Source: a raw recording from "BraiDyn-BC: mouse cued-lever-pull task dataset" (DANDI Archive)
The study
Water-restricted, head-fixed mice learn over 15 sessions to pull a lever with the right forelimb after a tone for water, while calcium activity is imaged across the dorsal cortex. Mice are also imaged at rest and under anaesthesia.

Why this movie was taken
It is one of many recordings, not chosen for what it shows, and may be uneventful. Awake, satiated male VGluT1-Cre::Ai162 mouse VG1-GC#63 (184 days old), resting session after training day 7; no tones or rewards, lever free to pull. GCaMP6s in excitatory neurons, imaged through intact skull, reports population activity, not single cells. Olfactory bulbs top, visual cortex bottom, left hemisphere left. Left panel: blue-excited fluorescence, fixed contrast. Right panel: blue minus violet dF/F against each pixel's 25th percentile in the clip, -6.6% (black) to +36.1% (white); some vessel signal may remain. Excerpt 0-59.4 s, 199 frames, 0.3 s each (9 raw frames averaged); brief events are blurred. Scale not recorded. Lever pulls: 3.4, 6.8, 8.2, 8.5, 8.9-9.4, 13.1-13.5, 15.5, 20.9, 29.0-29.3, 31.8, 33.6, 44.2 s. Licks: 6.8, 13.4, 28.9-29.2 s, and intermittently 46.5-54.5 s. Load-sensor movement is highest at 6-10 and 38-42 s.

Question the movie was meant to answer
How, if at all, does cortex-wide activity relate to spontaneous movement at rest?

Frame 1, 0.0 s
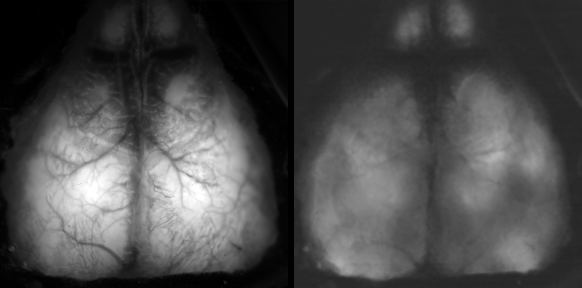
The dorsal cortex of an awake mouse is seen here as two linked hemispheres, with the olfactory bulbs in front, motor areas behind them, somatosensory cortex at mid-level and to the sides, retrosplenial cortex along the midline and visual areas at the back. VGluT1-expressing excitatory neurons carry GCaMP6s, which brightens as calcium enters during spiking and synaptic input. Each patch therefore sums many cell bodies and their neuropil, and lags and outlasts the firing. Thalamic input, callosal and long-range cortical axons, and arousal-related neuromodulators normally coordinate these areas, and in other mouse studies even small spontaneous movements engage much of the cortex. With no tone or reward here, the recording tests whether self-generated pulls, licks and body movements do so.

Before the first logged pull, the cortex is already moderately active: most of it sits above its own quiet baseline. Activity is patchy, stronger in medial somatosensory cortex, right frontal cortex and posterolateral visual areas on both sides (about 13-17% above baseline), lower in left frontal cortex and the olfactory bulbs, and weakest in medial posterior, probably retrosplenial, cortex. The hemispheres match only partly. This could be ongoing resting activity or the decaying trace of an earlier event; one frame cannot say. Raw brightness mainly reflects indicator expression, illumination and overlying vessels and skull, so it does not rank areas by activity.

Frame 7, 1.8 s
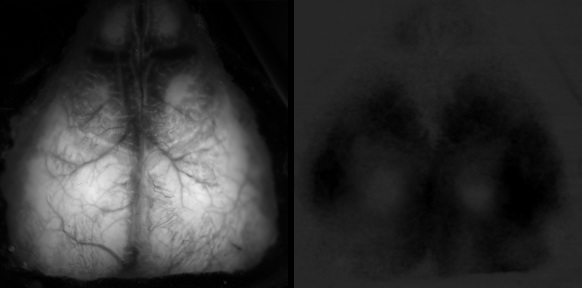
The cortex comes out of a widespread active episode into a quiet state in under two seconds, with no logged pull or lick. The areas do not switch off together. Frontal motor cortex falls first, reaching its baseline by 0.6 s and dropping below it by 0.9 s, while paired medial patches, probably limb and trunk somatosensory cortex, strengthen at 0.3 s and stay active to about 0.9 s. Posterior visual areas peak at around the same time, and the olfactory bulbs fade by 1.5 s. So the opening pattern was neither steady activity nor simple decay: excitation was still shifting from frontal to posterior areas.

The patches' similar timing in both hemispheres suggests shared callosal or thalamic drive. By 1.8 s frontal, lateral, probably whisker, and retrosplenial cortex sit lowest, consistent with a network-wide drop in firing as calcium is cleared. Residual haemodynamic signal could deepen this trough. An unlogged whisker or postural movement, or a spontaneous resting-state fluctuation, could have caused the episode.

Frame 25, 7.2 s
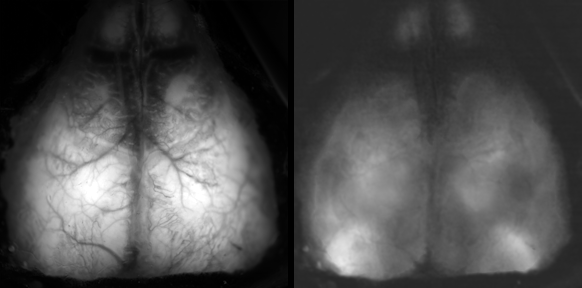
Two widespread episodes accompany the first two pulls, but they recruit different networks. From 2.1 s, about 1.3 s before the pull at 3.4 s, frontal motor cortex rises on both sides, joined within half a second by lateral, probably whisker and orofacial, cortex. Both stay active and peak at about 20% and 14% above baseline at 3.6 s, just after the pull, while the olfactory bulbs sit below baseline throughout. So long a lead fits movement preparation, but an unlogged whisker or postural movement could equally explain it. By 4.5 s the frontal areas have dropped below baseline while posterior cortex, mostly on the right, stays active, again a frontal-to-posterior order. By 5.1 s nearly the whole cortex lies in a very deep trough.

The cortex is close to baseline at 6.6 s. Medial somatosensory cortex leads the second episode at 6.9 s, just after the pull and lick at 6.8 s; by 7.2 s nearly all areas are active, with posterolateral visual areas strongest, then medial somatosensory cortex, and the bulbs raised. Load-sensor movement is high from 6 to 8 s, but its two-second averages cannot show which began first. Body feedback plus arousal probably drive this broader pattern. Vessel outlines at 6.9 s suggest some motion or blood-flow contamination.

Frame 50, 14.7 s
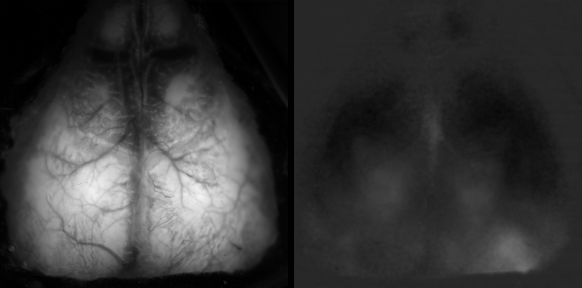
Cortex now separates two movement states. During the pull cluster and strong body movement, limb and trunk somatosensory cortex is already strong on both sides by 7.5 s, beside a posterolateral visual response that keeps growing until 7.8 s and is stronger on the left (about 34% above baseline against 25% on the right). Somatosensory cortex dominates from about 8.4 s, reaching 25-28% and staying strong at 9.6 s while visual activity fades. Sustained body feedback and arousal probably drive this. The right somatosensory patch is slightly stronger, whereas feedback from the right forelimb alone should favour the left, so whole-body movement is the likelier source. The olfactory bulbs brighten strongly too, perhaps as sniffing drives mitral and tufted cells; in awake mice, bursts of fast sniffing raise bulb activity even without odour (PMC3610170). Activity is fading by 10.8 s and gone by about 11.4 s, once load-sensor movement has eased.

The pulls at 13.1-13.5 s, with a lick, instead accompany frontal motor and lateral, probably orofacial, activity with little bulb response. Somatosensory cortex follows, peaking at 13.8-14.1 s as frontal cortex fades. By 14.7 s frontal and lateral areas are below baseline while right posterolateral visual cortex is active, repeating the earlier frontal-to-posterior order. Reduced firing or residual blood-volume signal could produce the trough; the bright midline strip probably reflects the sinus.

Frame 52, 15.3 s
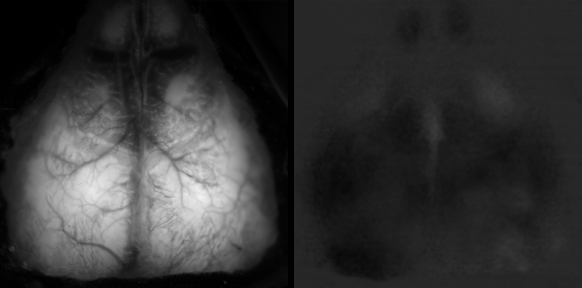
Activity and the quiet phase behind it are both moving from front to back, while frontal motor cortex starts a new cycle. At 15.0 s the trough is already lifting at its frontal edge, and by 15.3 s frontal cortex is barely active, mainly on the right. Meanwhile right posterolateral visual cortex fades, the medial somatosensory patches disappear, and lateral somatosensory and left posterior visual areas sink below baseline. This sequence suggests a travelling fluctuation of excitation and reduced firing rather than separate local events, though residual blood-volume signal could contribute to the trough.

Release from the trough begins before the pull at 15.5 s, but frontal cortex only exceeds its baseline in the 15.3 s frame, which may average across the pull itself. Its right-sided bias is not what a right-forelimb command alone predicts, since that should favour left motor cortex. Bilateral preparation, an unlogged facial movement or a spontaneous rebound all remain possible. The olfactory bulbs sit slightly below baseline, as around the 3.4 s pull. The midline strip stays nearly steady, supporting a sinus origin.

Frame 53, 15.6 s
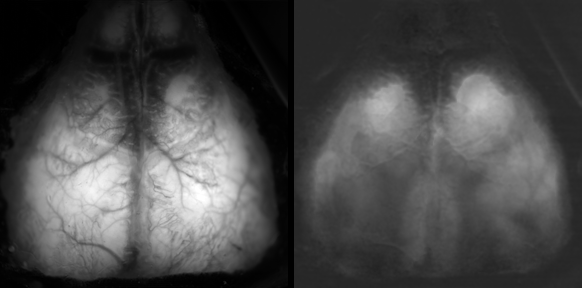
Frontal motor cortex fires strongly on both sides just as the lever is pulled. The weak rise at 15.3 s becomes the dominant activity within one frame, while lateral, probably whisker and orofacial, cortex also switches on and paired midline strips, probably retrosplenial cortex, rise weakly. GCaMP6s takes roughly 0.1-0.2 s to brighten after firing, so much of this firing probably falls around the pull at 15.5 s. Medial limb and trunk somatosensory cortex stays comparatively weak, unlike during the body-movement bout, which favours a motor and facial network over whole-body feedback.

The near-bilateral response suggests callosal or thalamic coupling, or facial movement alongside the pull, rather than a command confined to left motor cortex. Front, sides and midline rise together here, so the slow front-to-back wave proposed earlier does not describe this onset. The bulbs return to about baseline as frontal cortex climbs, weakening the idea that they are opposed. Sharp vessel and bone outlines do not mark area borders.

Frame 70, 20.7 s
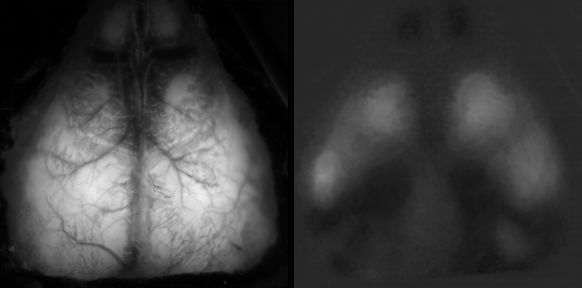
Cortex alternates between two networks here, and only the second comes with a logged pull. After the pull at 15.5 s, frontal and lateral activity collapses, leaving most of the cortex below baseline by 16.5 s. At 17.4-18.0 s, medial somatosensory and posterolateral visual areas, mainly the right, become active while frontal and lateral areas stay low and the olfactory bulbs brighten. No pull or lick is logged then, but load-sensor movement is about twice its average from 16 to 18 s, so body feedback and sniffing are likely contributors.

After another broad trough at 18.9 s, frontal motor cortex ramps up from about 19.2 s, some 1.7 s before the pull at 20.9 s, reaching about 10% above baseline by 20.4 s with little load-sensor movement. By 20.7 s it is strong on both sides, joined by lateral, probably whisker or orofacial, cortex, with a sharp focus on the left. Medial somatosensory cortex is near or slightly below baseline. So slow a lead favours preparation or facial movement over limb feedback; in other mice, cortex-wide activity predicts self-initiated lever pulls seconds ahead (PMC9671502). The last frame may include the pull. The bulbs dip again, so their opposition to frontal cortex looks recurrent but not strict.

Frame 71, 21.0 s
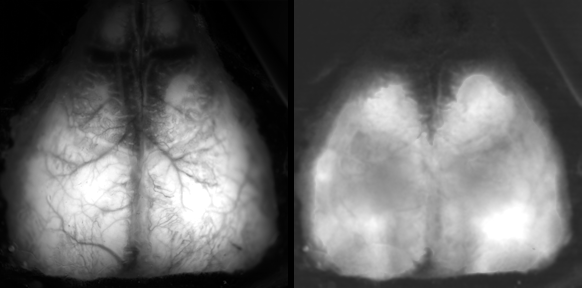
Almost the whole dorsal cortex becomes active within one frame around the pull at 20.9 s. Frontal motor cortex keeps rising on both sides, but the strongest response is now in right posterior cortex, probably at the border of visual and posterior parietal areas, with a weaker match on the left. Retrosplenial cortex also switches on, and medial limb and trunk somatosensory cortex climbs from around baseline yet stays the least active. Frontal cortex therefore led, but this time posterior areas joined it rather than replacing it.

So fast and broad a rise, also visible in raw fluorescence over the right posterior focus, points to synchronous firing more than slow blood-volume change. Shared thalamic drive or an arousal surge at movement onset could produce it. The pattern differs from 7.2 s, when somatosensory cortex was strong, frontal cortex weak and the bulbs raised. Here load-sensor movement averages only half its session mean and the bulbs stay low, so vigorous body movement is not required. The right-sided peak argues against feedback from the right forelimb alone.

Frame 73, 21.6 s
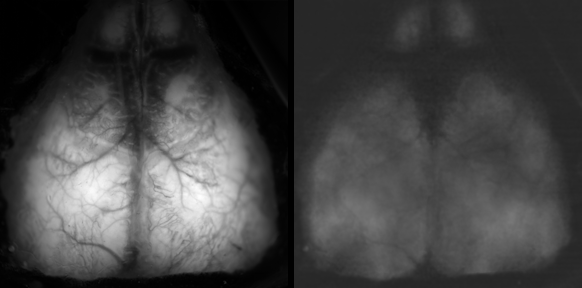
The cortex-wide burst at the pull ends almost as fast as it began. Frontal motor, lateral, retrosplenial and posterior areas all start falling by 21.3 s, and by 21.6 s only weak, diffuse activity remains above baseline. Frontal cortex drops from strong to faint, while the right posterior focus and its left counterpart stay slightly higher. Because that focus also started highest, this is at most a hint of the earlier frontal-to-posterior order. Medial somatosensory cortex declines without a peak of its own, so no sustained limb or trunk feedback response follows this pull.

GCaMP6s usually decays over several hundred milliseconds or longer, so most excess firing had probably stopped by about 21.0 s. Recurrent inhibition or withdrawal of a shared thalamic or arousal drive could end it; imperfect blood-volume correction could steepen the fall.

The olfactory bulbs do the opposite, rising on both sides from below baseline, perhaps with a sniff. This renews the case for their opposition to frontal cortex, though residual blood signal could contribute.

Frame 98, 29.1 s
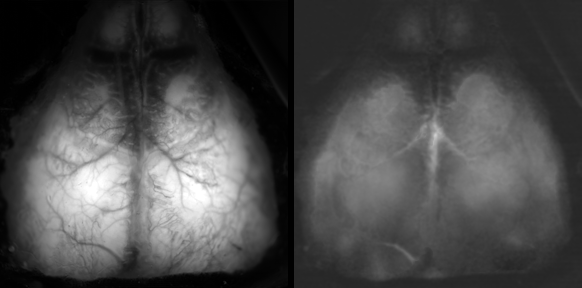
Cortex runs through a slow cycle of rest, in which retrosplenial cortex takes the lead, and then switches networks around the next pull. By 22.8 s nearly all of it is below baseline, as after earlier episodes, which could be reduced firing or residual blood-volume signal. Recovery is staggered: retrosplenial cortex rises first at 23.1 s, then a strip of right lateral, probably whisker, cortex from 23.4 s, with frontal areas following weakly. By 26.7 s retrosplenial cortex is the most active area, about 16% above baseline, and frontal motor, lateral and visual areas are active on both sides, while medial limb and trunk somatosensory cortex stays near baseline and the bulbs dip. No pull or lick is logged and load-sensor movement is about a tenth of average, so frontal activity is not specific to pulls; unlogged whisking or a default-mode-like resting state could explain it.

By 28.5 s retrosplenial and visual activity has weakened and frontal cortex is rising again, about half a second before the pull at 29.0 s. At 29.1 s, during the pull and licks, medial somatosensory cortex turns on bilaterally as frontal cortex strengthens. Limb and body feedback probably contributes. The bright sinus and vessel branches indicate motion or imperfect blood correction, so response size is uncertain.

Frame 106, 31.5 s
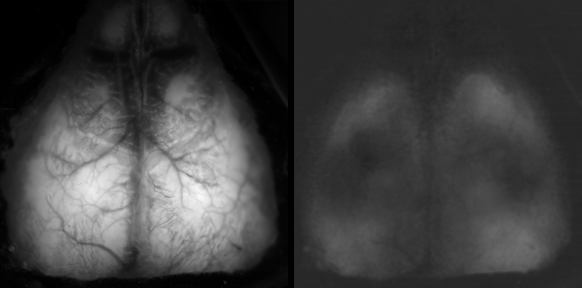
Limb and trunk somatosensory cortex outlasts the pull, then the network empties and frontal cortex starts a new cycle. By 29.4 s frontal, lateral and medial somatosensory areas are all active. Frontal activity then fades, while the medial somatosensory patches keep rising to peak at 29.7-30.0 s, about 22% above baseline and nearly matched across hemispheres, half a second or more after the pull ended. GCaMP6s decay alone should not make a patch keep rising, so continuing body feedback is likely; load-sensor movement averages 2.5 times its mean from 28 to 30 s. The olfactory bulbs and posterolateral visual areas also brighten by 30.0 s, repeating the bulb-somatosensory pairing of the body-movement bout.

By 31.2 s most cortex is at or below baseline, with only faint medial patches remaining. Anterolateral frontal cortex is already rising on both sides; by 31.5 s it is stronger, joined by posterolateral visual cortex, just before the pull at 31.8 s. This again fits preparation, or facial movement. The sinus and vessel signal vanishes within about a second, favouring brief motion over slow blood-volume change at 29.1 s.

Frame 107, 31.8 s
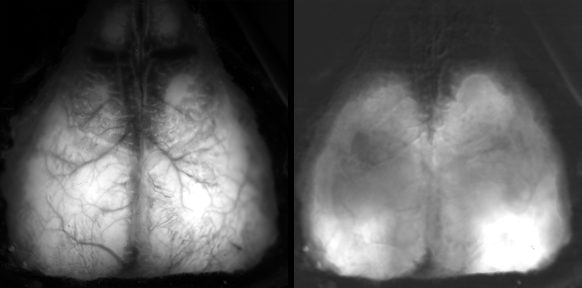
Nearly all of the dorsal cortex fires together as the lever is pulled, repeating the burst at 20.9 s: frontal cortex is active beforehand, then posterior areas overtake it. In one frame, right posterolateral visual cortex goes from weak activity to the top of the display range, so its true peak is hidden; raw fluorescence also rises near its front edge. Its left counterpart responds less. Frontal motor, retrosplenial and lateral rim areas rise on both sides, while central somatosensory cortex climbs from near or below baseline but stays weakest, with a dim left patch. The olfactory bulbs stay low.

This recurrence favours a shared thalamic or arousal drive at movement onset over limb feedback, which should be strongest in left somatosensory cortex. Posterior areas were already rising at 31.5 s, so the drive may precede the pull. The repeated right-sided bias could reflect visual input from the left eye or uneven network excitability. Faint vessel outlines suggest slight motion or residual blood signal, but this broad rise is probably mostly neural.

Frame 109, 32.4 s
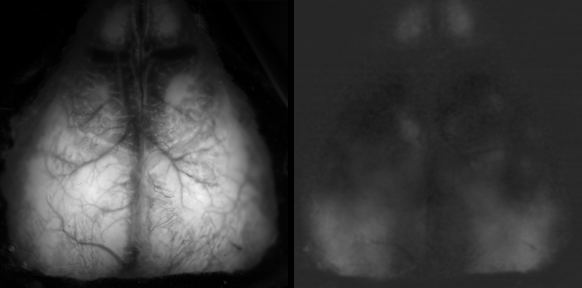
The cortex-wide burst at the pull shuts off within about 0.6 s, and this time posterior areas clearly outlast frontal ones. By 32.1 s every area has dropped. By 32.4 s frontal motor and lateral, probably whisker, cortex are below baseline, while posterolateral visual cortex stays moderately active on both sides. This supports the frontal-to-posterior order that was only hinted at after the 20.9 s pull, although the visual areas also started highest. The right visual focus has fallen most, leaving the hemispheres nearly matched, so its right-sided excess was brief.

Such a fast fall leaves little room for firing much beyond the pull, given GCaMP6s's slow decay; recurrent inhibition or loss of shared drive probably ends it, and residual blood signal could deepen the frontal trough. Only a small left medial frontal spot and a faint right somatosensory patch remain, so sustained limb feedback is again absent.

The olfactory bulbs rise by 32.1 s, before frontal cortex goes below baseline, as after the 20.9 s pull; a sniff following the movement is one possible cause.

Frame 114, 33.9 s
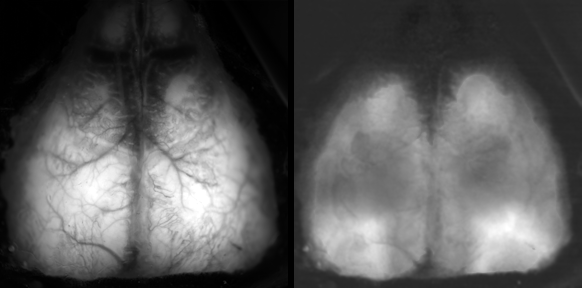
The cortex falls into its deepest quiet phase since the 31.8 s burst, then fires together again around the pull at 33.6 s. Visual activity drains away by 32.7 s, and by 33.0 s frontal and lateral areas are far below baseline. The trough then moves backward: at 33.3 s frontal cortex has recovered to about baseline, slightly above it on the right, while lateral and posterior areas are lowest. Such staggered recovery fits a brief network-wide drop in firing, though residual blood signal may deepen it.

By 33.6 s every area is active, frontal motor cortex most. By 33.9 s posterolateral visual cortex overtakes it, again strongest on the right, with central somatosensory cortex weakest. This is the third such burst, favouring a recurring shared drive. Visual cortex was still silenced at 33.3 s, so its early rise before the 31.8 s pull is not a consistent feature; only the frontal lead repeats. The olfactory bulbs dip at 33.6 s, again opposing frontal cortex.

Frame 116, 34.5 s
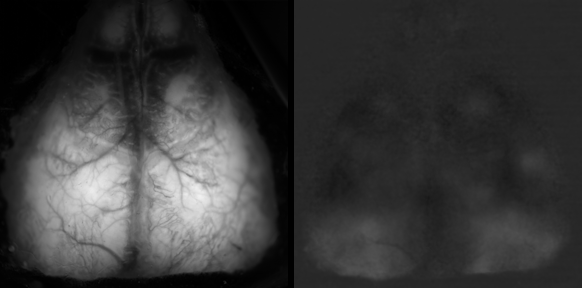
The third cortex-wide burst at a pull shuts off as the others did, with visual cortex the last area still clearly active. By 34.2 s every area has fallen steeply; by 34.5 s frontal motor cortex is near baseline, with only a faint right-sided remnant, and most lateral cortex is slightly below it. Posterolateral visual areas stay weakly active and nearly matched across hemispheres, so their right-sided excess was again brief. Their higher starting level may explain part of this persistence.

Raw fluorescence also dims. The loss is fast for GCaMP6s, so excess firing probably ended by about 33.9 s, and imperfect blood-signal subtraction may steepen the drop. Recurrent inhibition or loss of a shared drive remains plausible.

A small right lateral patch, perhaps whisker or neighbouring somatosensory cortex, outlasts its surroundings without a left match. Central somatosensory cortex shows no later peak, again arguing against sustained limb feedback. The olfactory bulbs only reach about baseline within a second of the pull, so a prompt bulb response is not consistent, though a slower one is not excluded.

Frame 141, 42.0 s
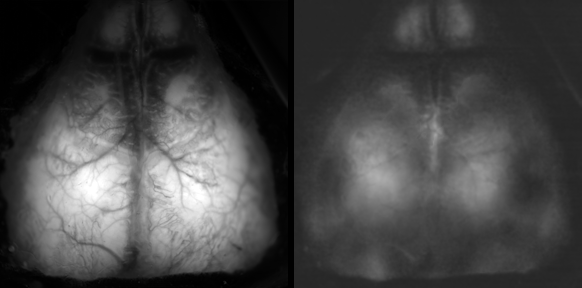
Whole-body movement now recruits limb and trunk somatosensory cortex without any logged pull or lick. The cortex first empties: at 35.7 s most areas behind frontal cortex lie below baseline, and by 36.9 s the trough is concentrated in visual cortex, again receding from front to back. Medial somatosensory cortex rises on both sides from 37.5 s, slightly before the 38-42 s period of high load-sensor movement, and by 38.4 s posterolateral visual areas are active too. Somatosensory activity strengthens to just over 20% above baseline through 39.6-40.8 s while visual activity, strongest on the left at 38.4 s, fades. This repeats the 6-10 s bout and ties the network to body movement rather than pulling.

Activity lasting over four seconds suggests continuing sensory feedback and arousal, rather than GCaMP6s decay after one burst; its early onset leaves room for a motor or arousal signal before the largest movement. The right patch leads until 40.8 s, but the left is slightly stronger by 42.0 s, perhaps as limb use or posture shifts. The sinus and vessel signal indicates some motion or blood contamination.

The olfactory bulbs stay active throughout the bout, perhaps with sniffing. They were also bright at 35.7 s alongside anterolateral frontal activity, which weakens the proposed bulb-frontal opposition.

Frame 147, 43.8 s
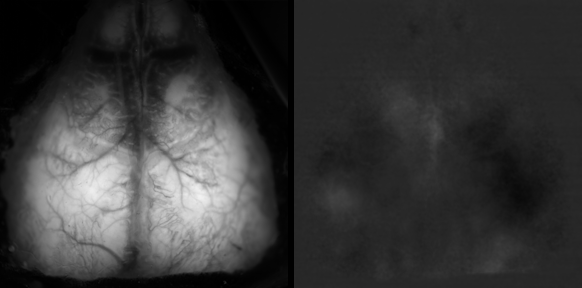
Limb and trunk somatosensory cortex and the olfactory bulbs shut down together as the body-movement bout ends. Somatosensory activity holds on both sides at 42.3 s and eases through 42.9 s, then falls steeply by 43.2 s and is gone by 43.5 s. The bulbs stay bright until 42.9 s and drop in the same step. Pure GCaMP6s decay should be fastest at first, so this late collapse suggests that firing continued for nearly a second after the strongest load-sensor movement. Lingering postural feedback or arousal could sustain it, and the shared ending suggests that sniffing and body movement stopped together.

Frontal areas had faded earlier, and the trough that follows is deepest in right lateral, probably whisker, cortex, without an equal left match. By 43.8 s only weak spots remain, in left medial frontal, left posterolateral and right posterior visual cortex. The left frontal spot lies opposite the right forelimb and precedes the 44.2 s pull, but it is too faint to call preparation.

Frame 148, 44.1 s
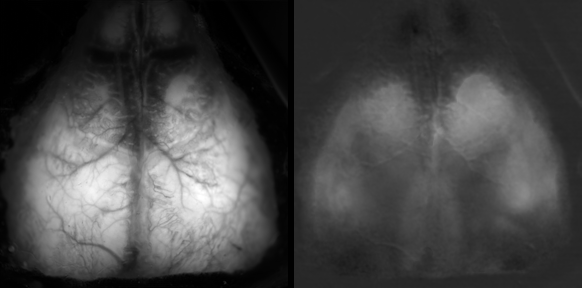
Frontal motor and lateral, probably whisker and orofacial, cortex switch on together around the pull at 44.2 s, ending the quiet phase within one frame. This frame may average across the pull, so a true lead cannot be separated from activity during it. Paired midline strips, probably retrosplenial, rise weakly, while central limb and trunk somatosensory cortex stays low and the most posterior visual cortex remains near or below baseline. The pattern matches the onset at 15.6 s and again favours a motor and facial network over limb feedback.

Right lateral cortex goes from the deepest trough to one of the strongest foci, so its low state did not prevent recruitment; a release from reduced firing or fresh facial input could explain this. Frontal activity is bilateral and slightly stronger on the right, so the faint left spot at 43.8 s did not grow into a left-dominant forelimb command. The olfactory bulbs dip as frontal cortex rises, as around several earlier pulls. Vessel outlines suggest slight motion or residual blood signal.

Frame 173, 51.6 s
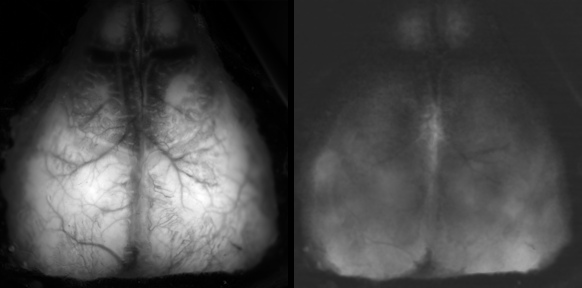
Cortex passes from the pull through a body-movement state into a longer-lasting frontal and lateral network that overlaps licking. Frontal activity peaks at 44.4 s and fades; by 45.3 s limb and trunk somatosensory cortex is active on both sides along with the olfactory bulbs, while lateral, probably whisker, cortex is back near baseline. By 45.6 s visual and retrosplenial areas join. Load-sensor movement is over three times average from 44 to 48 s, so body feedback is likely.

Lateral cortex recovers by 45.9 s, before the first lick at 46.5 s, so whisker or postural movement may start it. By 48.0 s an arc from frontal motor to lateral, probably whisker and orofacial, cortex is strong on both sides. Tongue and jaw commands plus facial feedback probably sustain it. At 49.2 s posterior visual areas join on both sides. They are quiet again at 50.4 s, while a weaker arc and a left lateral focus persist, and they return by 51.3-51.6 s. Visual activity therefore fluctuates within the licking period, perhaps with arousal.

The left olfactory bulb drops to baseline or slightly below at 47.1-47.7 s while the right stays clearly active. Bulb-frontal opposition cannot explain such a one-sided change; unequal airflow through the nostrils is only a guess. The midline strip rises and falls with neighbouring cortex and stands out when cortex is weak, as a sinus signal might.

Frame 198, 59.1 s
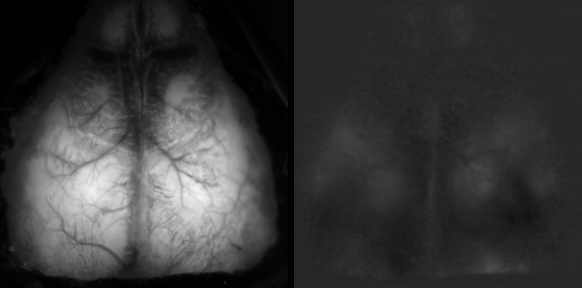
Cortex ends the clip with a large frontal-to-posterior cycle that begins around the last lick, during raised body movement. Licks have become sparse: only one is logged between 52 and 54 s. The frontal-lateral arc is low at 52.8 and 54.0 s but partly returns at 53.1-53.7 s, so its link to licking is loose. Chiefly active at 52.8-53.4 s are a right posterolateral focus, perhaps at the whisker-parietal border, and a left somatosensory patch.

Frontal and lateral cortex rise from 54.6 s, just after the lick at 54.5 s, and by 55.2 s frontal, lateral and somatosensory cortex are strong on both sides while most visual cortex lags. Right posterior visual cortex peaks at 56.1 s, well above the left. By 56.7 s frontal activity has faded, leaving limb and trunk somatosensory cortex, posterior visual areas and the bulbs active. Load-sensor movement averages two to three times its mean from 54 to 58 s, so body movement and its feedback, with arousal, probably sustain the episode; a facial movement could start it.

A frontal-lateral trough follows at 57.9 s and lies in posterior cortex by 59.1 s, with faint somatosensory recovery; reduced firing or residual blood signal could contribute. The bulbs outlast somatosensory cortex, so their pairing is loose.

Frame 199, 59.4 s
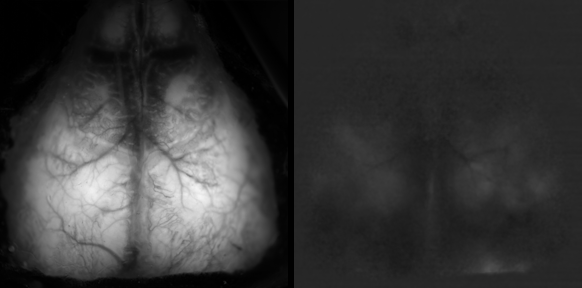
The cortex ends the clip in a quiet phase, with the trough still draining backward. The pocket of low activity in right posterolateral cortex, probably at the border of visual and parietal areas, lifts to slightly above baseline within one frame, while visual cortex behind it stays slightly low. This continues the front-to-back recovery seen after earlier episodes. A local return of firing is likely, although residual blood-volume signal could contribute.

Limb and trunk somatosensory cortex stays weakly active on both sides, but the areas in front of and lateral to it fade, so no new cortex-wide burst is starting. Medial cortex beside the sinus, probably retrosplenial, sinks slightly. The olfactory bulbs slip from faintly active to about baseline or just below without any frontal rise, so their dips do not require frontal activation. The bright strip at the right posterior edge barely changes and is probably a motion or window-edge effect rather than visual activity.

